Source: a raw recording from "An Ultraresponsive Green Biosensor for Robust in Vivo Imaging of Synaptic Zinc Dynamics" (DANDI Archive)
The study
Many cortical synapses release zinc with glutamate. The authors ask whether hpGRISZ, a green sensor that brightens with extracellular (synaptic) zinc, can report sound-evoked zinc in mouse auditory cortex in vivo, before and after infusing the extracellular zinc chelator ZX1 or ACSF (control).

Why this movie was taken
It is one mouse of the wide-field ZX1 set (SY0128, PV-Cre female, P88, AAV-delivered sensor in neurons, right auditory cortex; 470 nm excitation). Top row: before ZX1, mean of 34 trials. Bottom row: after, 33 trials, begun 172 min after the top row's ended. Left: fluorescence, with separate contrast per row, so brightness cannot be compared between rows. Right: dF/F against the 1 s before sound (mid-grey none, white +1.27%, black -1.27%, shared), from the middle half of trials at each pixel, smoothed, dim pixels damped. Broadband sound (6-64 kHz, 60 or 70 dB pooled; duration not stated) starts at 1.5 s. Clip 0 to 8.4 s, 85 frames, about 0.1 s apart (two 20 Hz frames averaged). No scale given; view may be rotated or mirrored. Not corrected for bleaching, movement, stray light or blood flow; averaging hides single trials.

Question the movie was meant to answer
Does fluorescence over auditory cortex change around the sound, when and where, and does this differ between the rows?

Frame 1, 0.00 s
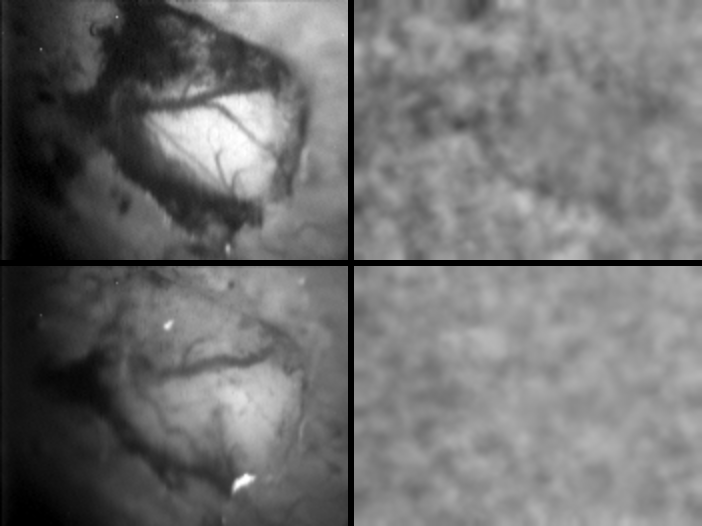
The auditory cortex here is at rest, 1.5 s before the sound. Its neurons carry hpGRISZ, which reports zinc outside the cell. In other work, the transporter ZnT3 loads zinc into the vesicles of many cortical glutamatergic neurons, so spikes that release glutamate also release zinc into the cleft and nearby space, where it modulates NMDA, AMPA and other receptors. Broadband sound should drive thalamic input and then these intracortical synapses. If enough zinc escapes, the sensor should brighten, and ZX1, which binds extracellular zinc, should blunt that rise.

The exposed cortex glows within the craniotomy, crossed by pial vessels that look dark because haemoglobin absorbs the excitation and emission light. The same large vessel spans both rows, so the tissue is recognisably the same, although after ZX1 the fine vessels are less distinct and the surface and margins have changed over the hours between.

Neither dF/F map shows a focal response. The pre-ZX1 map is mottled around zero, calmer over the bright cortex, and the post-ZX1 map is faintly and evenly above zero. Because that offset ignores the cortical outline, it probably reflects bleaching or lamp drift, not zinc. Resting zinc cannot be compared between rows, and later blood-volume changes could mimic or mask a sensor signal.

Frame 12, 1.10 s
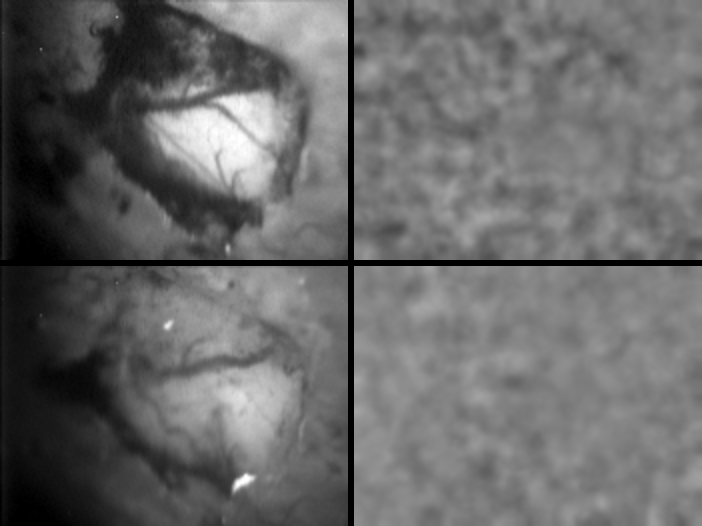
The auditory cortex is still at rest, 0.4 s before the sound, and no zinc signal stands out in either condition. In both maps the mottling rearranges from moment to moment and no patch over the cortex persists or grows, so neither spontaneous synaptic activity nor anticipation of the sound leaves a visible trace. Averaging over trials would cancel any spontaneous release not locked to the sound.

The faint positive offset after ZX1 has faded to about zero, evenly across cortex and surroundings. That fits the earlier reading of bleaching or lamp drift, since a fall in synaptic zinc should follow the sensor-bearing tissue. Values close to zero are also partly built in, because this moment lies within the 1 s reference period. The pre-ZX1 map stays calmest over the brightly fluorescent cortex, probably because more light there means less noise, so a focal response should be easiest to detect there.

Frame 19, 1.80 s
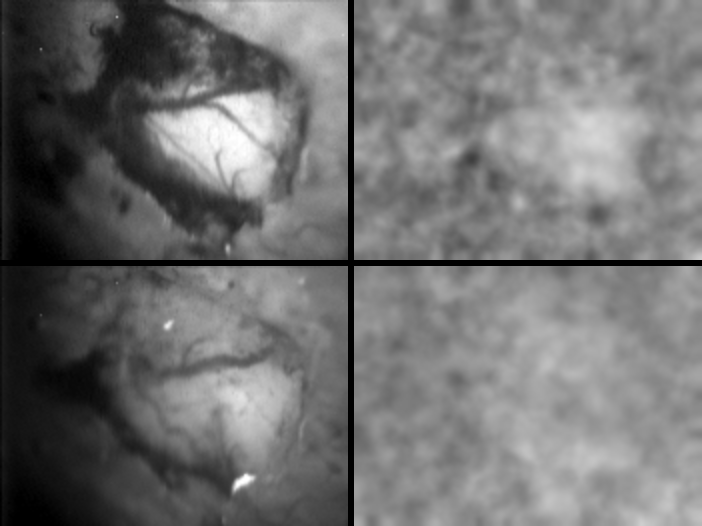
The auditory cortex has begun to respond to the sound. Before ZX1, little stands out 0.1 s after onset, but by 0.2 s a patch brightens over the exposed cortex, and by 0.3 s it reaches about +0.55%, with the surround near zero. The wider end, around the small branching vessel, leads the narrow end. Thalamic drive probably recruits intracortical terminals that release zinc onto hpGRISZ-bearing neurons; in other work some auditory thalamic neurons also release zinc in the cortex (PMC10256168), so part could be thalamic. The lead may reflect earlier or stronger local activity, or more sensor.

After ZX1, fluorescence rises at about the same time to about +0.3%, but tissue across the large vessel and outside the cortex rises almost as much. Most of this rise is therefore not specific to auditory cortex and need not be zinc; movement, stray light or broad tissue autofluorescence could cause it. What the cortex adds above the surround is only about 0.1%, far less than before ZX1, as chelation would produce, though sensor loss or the hazier surface could too. Increased blood volume would darken the tissue, so it does not explain the brightening.

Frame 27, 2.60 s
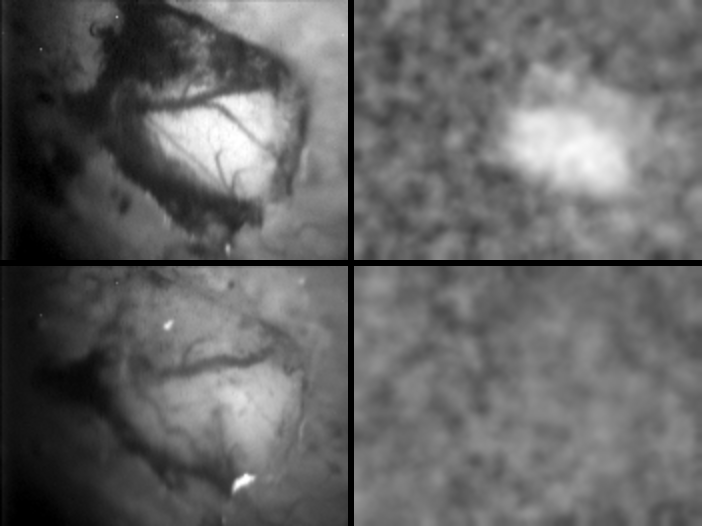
Before ZX1, the auditory cortex builds its response to a peak of about +1% some 0.8 s after sound onset, then holds most of it to 1.1 s. The wider end rises first and peaks by about 2.2 s; the narrow end follows by about 0.2 s and is still at its height at 2.6 s, so the patch fills the brightly fluorescent cortex. This is far slower than synaptic transmission, so hpGRISZ is probably integrating zinc that accumulates outside terminals faster than diffusion and uptake remove it, with slow unbinding perhaps prolonging the signal. Because sound duration is unknown, persistence need not mean continued release.

After ZX1, the cortex peaks at only about +0.4%, 0.5 s after onset, and is back at its pre-sound level by 2.6 s. About half of that peak is shared by surrounding tissue, which falls faster and is already below zero at 2.6 s. The cortex therefore keeps a small excess of 0.15-0.2% over its surround, against about 0.95% before ZX1. Unbound zinc or flavoprotein fluorescence could supply it; in other mice flavoprotein signals in auditory cortex peak 0.4-0.5 s after sound (PMC5043382). Chelation fits the large loss, but sensor loss, haze or weaker neural activity could also contribute.

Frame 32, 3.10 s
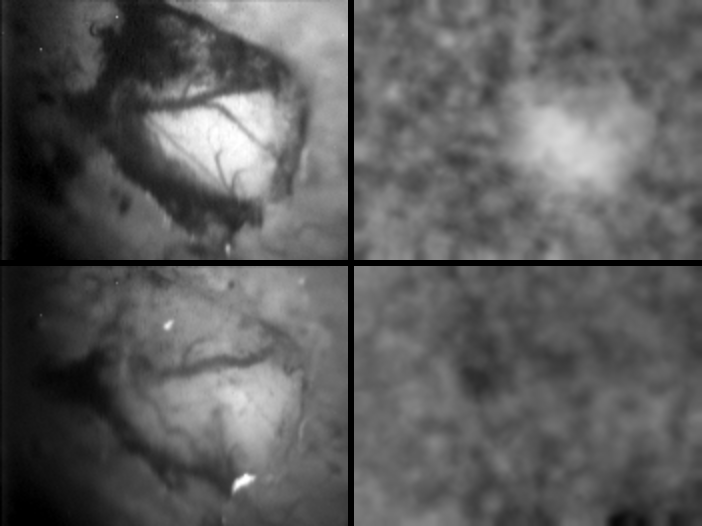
The auditory cortex is now slowly losing its sound-evoked signal before ZX1. The patch falls from about +0.8% to +0.5% between 2.6 and 3.1 s, but the surround sinks too, to nearly -0.3%, so the cortical excess drops only from about 0.95% to 0.75%. It fades fastest at the wider end, where the rise began, leaving the narrow end slightly brighter. hpGRISZ probably reports zinc being cleared locally by diffusion, buffering and uptake, with slow unbinding stretching the decay. Micrometre-scale diffusion would be invisible at this magnification.

Functional hyperaemia is another candidate for the cortical fade: in other cortical imaging, haemodynamic signals begin about a second after sound (PMC5043382), and haemoglobin darkens the tissue. The wider end, with more visible vessels, could be affected more. After ZX1, the whole field sinks to about -0.3 to -0.45% by 3.1 s, outside the cortex at least as much as within it. Such a broad dip is not a local blood response to auditory activity; movement or changing light is likelier. The cortex still lies about 0.1% above its surround, so no opposing cortical dip is hiding a large sustained signal, though partial masking remains possible.

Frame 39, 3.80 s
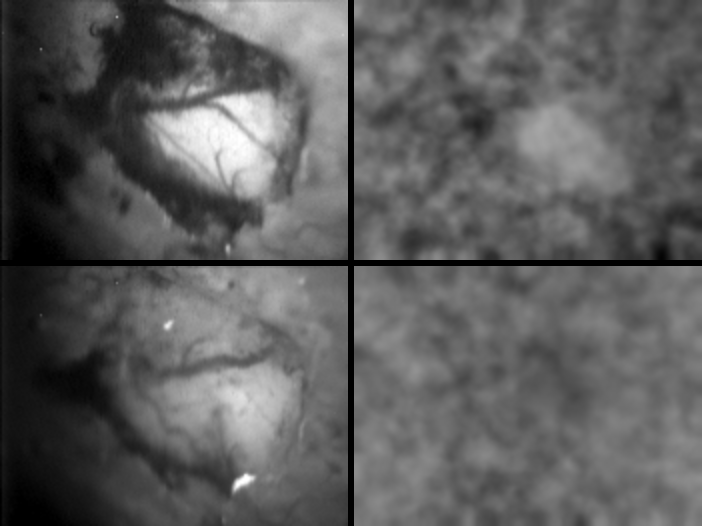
The auditory cortex before ZX1 continues to lose its sound-evoked signal. It falls from about +0.5% to its pre-sound level by 3.8 s, but part of that fall is shared: the surround also sinks, to about -0.4%. Measured against the surround, the cortical excess drops by about a third, from 0.75% to about 0.5%, roughly half its peak 2.3 s after onset. The wider end has fallen further than the narrow end, so the remnant retreats within the brightly fluorescent cortex and nothing spreads beyond it. That fits zinc leaving sensor-bearing neurons through clearance and unbinding at locally different rates, although greater blood volume at the wider end could produce the same gradient.

After ZX1, no sustained brightening returns. The field recovers toward zero, fastest outside the cortex, while exposed cortex stays near -0.2%. A small dark area begins to emerge at the small central vessel. This could be a haemodynamic darkening, which would mean that sound still drives some activity, but it is weak. Irreversible bleaching alone would not reverse, so lamp fluctuation, movement or a blood-related change is likelier for the field-wide dip and recovery.

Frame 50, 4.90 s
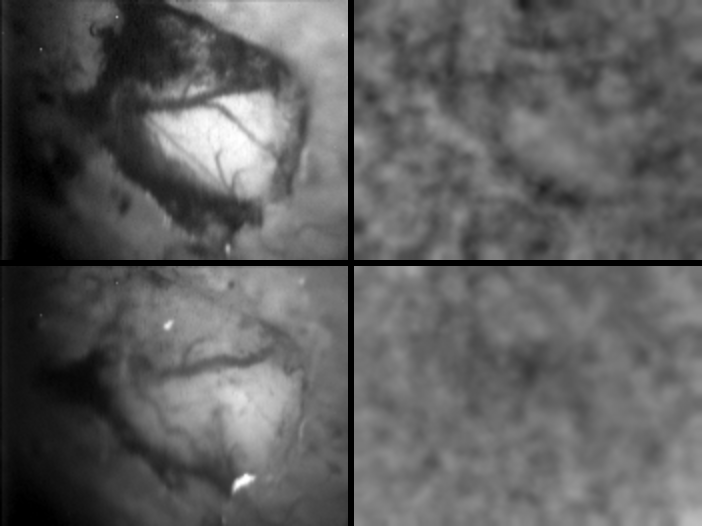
Before ZX1, the auditory cortex has almost finished clearing its sound-evoked signal. It passes below its pre-sound level at about 3.9 s and reaches about -0.2% at 4.9 s, yet the surround is steady near -0.4%, so a remnant of about 0.2% survives 3.4 s after onset, mostly toward the narrow end. With the surround now level, this slowing tail is the cortex's own: it fits a shrinking excess of extracellular zinc being cleared, together with slow unbinding from hpGRISZ. Rising blood volume could also pull the signal down, so the decay is not a pure measure of zinc clearance. Paired light and dark bands along the craniotomy and cortical edges at 4.9 s probably reflect slight movement.

After ZX1, the cortex still shows no second rise. It and the tissue across the large vessel stay near -0.2% while the outer margins return to about zero. Within that dip, a dark area at the small central vessel is now present in nearly every frame, about 0.2% below neighbouring cortex, with fainter darkening at the large vessel. Its location, lateness and persistence favour vessel dilation or greater blood volume, which would imply some surviving sound-driven activity, although slight local vessel movement could mimic it.

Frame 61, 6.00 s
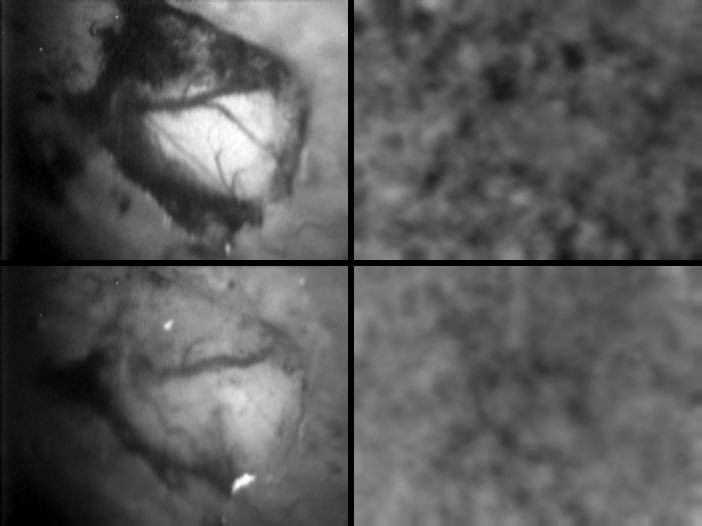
Before ZX1, the auditory cortex has lost nearly all of its sound-evoked excess. The patch is barely separable from its surround from about 5.1 s, exceeding it by less than 0.1%, and by 6.0 s, 4.5 s after onset, cortex and surround are both near -0.5%. Most of the zinc excess has therefore probably been cleared and released by hpGRISZ, though this field-wide baseline fall, half as large as the peak response, could hide a small remnant. The sharper cortical outline at 5.8 s comes from dark edges whose pattern flickers between frames, so it probably reflects movement, not renewed zinc release.

After ZX1, the exposed cortex darkens from about -0.2% to -0.3%, but tissue outside it falls by a similar amount, so this deepening is not evidence of a growing cortical blood response. The small dark area at the central vessel remains in place, about 0.2% below neighbouring cortex, and that local part still fits a blood-volume increase. The late dark phase of flavoprotein signals described in other work could contribute, and shifting dark lines along the large vessel and cortical edge keep movement possible, so surviving sound-driven activity remains tentative.

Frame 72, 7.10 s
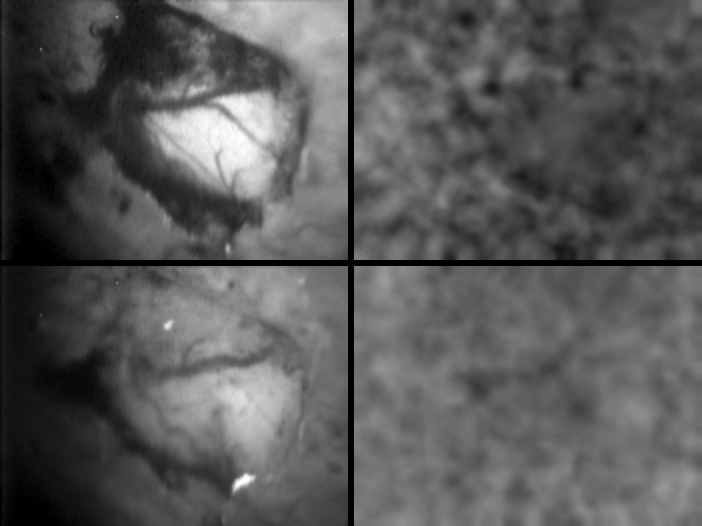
Before ZX1, the auditory cortex has finished its visible response and now shares a baseline fall with the rest of the lit field. Cortex and bright surround sink together, from about -0.5% at 6.0 s to about -0.6 and -0.55% at 7.1 s, with no clear difference between them; very dim tissue looks less dark only because dim areas are damped in this map. This is therefore not evidence that cortical zinc has fallen below its resting level, nor of bleaching confined to hpGRISZ-rich tissue. Lamp drift, bleaching of fluorescence throughout the field, or movement explains it more simply. The dark cortical rim varies in shape but persists, as a slight lasting shift of the tissue would produce.

After ZX1, the broad dip eases to about -0.2% by 6.6 s inside and outside the cortex, so it gives little support for a cortical blood-volume signal. The small dark area at the central vessel, however, remains about 0.2% below neighbouring cortex, a local vascular change or vessel displacement. A dark trace along the large vessel at 7.1 s is brief. Neither condition shows renewed brightening that would suggest further zinc release.

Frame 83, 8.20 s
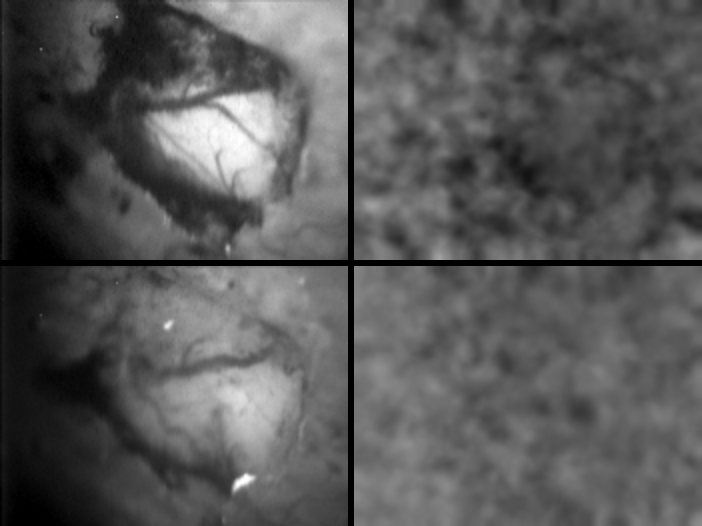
The auditory cortex shows no new sound-locked response in either condition. Before ZX1, cortex and bright surround hold near -0.6% through 8.2 s, 6.7 s after onset, neither clearly deepening nor recovering. The cortex is at most about 0.1% below the surround, too little to identify sensor bleaching, lingering blood volume or lowered zinc. The dark rim at the narrow end and lower edge flickers in shape but stays dark overall, again favouring a slight displacement.

After ZX1, the cortex sinks slowly to about -0.35%, matched by tissue outside it. The trace along the large vessel at 7.1 s is gone by 7.3 s, too brief for typical dilation and recovery, so displacement or noise is likelier there. The small dark area at the central vessel continues in most frames, so that weak vascular candidate remains.

Across the clip, a strong, sustained sound-evoked brightening of the cortex appears only before ZX1; afterwards the cortex keeps about a fifth of it above the surround, for roughly 1.5 s. This fits chelation of synaptic zinc, but one mouse hours later, without its ACSF control here, cannot exclude sensor loss, haze or weaker activity. ZX1 itself could weaken activity: in other work it reduced principal-neuron responses to sounds of 60-80 dB but enhanced those of inhibitory interneurons (PMC5876454).

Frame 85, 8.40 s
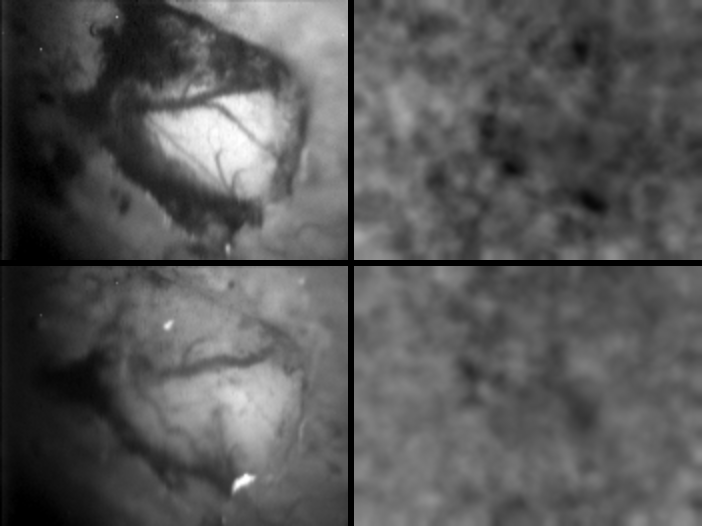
The auditory cortex ends the clip, 6.9 s after sound onset, without a new sound-locked response in either condition. Before ZX1, the brightly fluorescent cortex remains about 0.6% below its pre-sound level, with the lit surround nearly as low. The hpGRISZ signal therefore shows no renewed zinc release, and most of the remaining deficit belongs to the whole field, not to cortical zinc. Dark spots at the cortex's narrow end and lower edge change shape and place within 0.1 s, too fast for zinc clearance or vessel dilation, so slight movement or noise is likelier.

After ZX1, cortex and surround both lie 0.3-0.4% below zero. The small dark area at the central vessel is present in all of the last three frames, 0.2-0.3% below neighbouring cortex. A local vascular response is credible, but without a blood-sensitive measurement it cannot be separated from slight vessel displacement. The recording stops before showing whether the field-wide fall reverses, which would have helped distinguish drift or movement from irreversible bleaching.

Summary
Cortical neurons carrying hpGRISZ report zinc outside the cell. In other work, ZnT3 loads zinc into many glutamatergic vesicles, so sound-driven spikes can release it with glutamate. Before ZX1, auditory cortex was quiet until sound at 1.5 s. A patch brightened by 1.7 s, first at the wider end, peaked near +1% at 2.3 s and remained strong at 2.6 s. The surround then sank too. Measured against it, the cortical signal fell to half its peak by about 3.8 s, fastest at the wider end, was about 0.2% at 4.9 s and barely separable from about 5.1 s. Later, cortex and lit surround drifted together to about -0.6%, so the late undershoot is largely not cortical.

The slow response probably reflects extracellular zinc accumulating and clearing, filtered by sensor unbinding, although blood volume may shape the decay. After ZX1, a weak rise to about +0.4% began at about the same time, half of it shared with surrounding tissue, and was back at zero by 2.6 s before a field-wide dip near 3.1 s. The cortex alone kept a 0.1-0.2% excess until about 3.1 s. ZX1 removing released zinc fits this difference but is not proven by it.

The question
Yes, fluorescence changes after sound, and the rows differ. Before ZX1, the brightening starts about 0.2 s after onset, stays centred on the brightly fluorescent cortex and lasts over 3 s. After ZX1, the cortical excess over its surround is about a fifth as large and lasts about 1.5 s. The contrast is clearest at 2.6 s and still present at 3.8 s; 0.00 s shows no focal response, and 7.10 and 8.40 s show no brightening remaining.

The movie answers when, where and whether the rows differ clearly for this mouse, but the cause only partly. Sensor loss, surface haze, blood flow or weaker neural activity could contribute, and ZX1 itself changes sound responses: in other work it reduced principal-neuron responses and enhanced those of inhibitory interneurons (PMC5876454). The ACSF control is absent here.

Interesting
1. Two fluctuations overlap. One, outside as well as inside the cortex, rises briefly after sound and then sinks; it is clearest after ZX1 and probably reflects movement or light. The other is confined to cortex, large before ZX1 and small after. The small remainder could be unbound zinc or flavoprotein fluorescence, which in other mice peaks 0.4-0.5 s after sound (PMC5043382). High confidence in the shared part, moderate in the remainder, low in causes. Test with sensor-free and zinc-insensitive-sensor mice, and ZnT3 knockouts.

2. Before ZX1, the wider end leads by about 0.2 s, but the narrow end stays brighter after 2.6 s. Local activity, zinc clearance or more blood at the wider end could cause this. Moderate confidence in the pattern, low in its cause. Test with electrophysiology and haemodynamic correction.

3. After ZX1, a dark area at the small central vessel emerges after 3 s and stays about 0.2% below neighbouring cortex from 4 s to the end. It could be vascular, implying surviving neural activity, or slight vessel movement. High confidence in the dip, low in its cause. Test with haemoglobin-sensitive reflectance imaging.

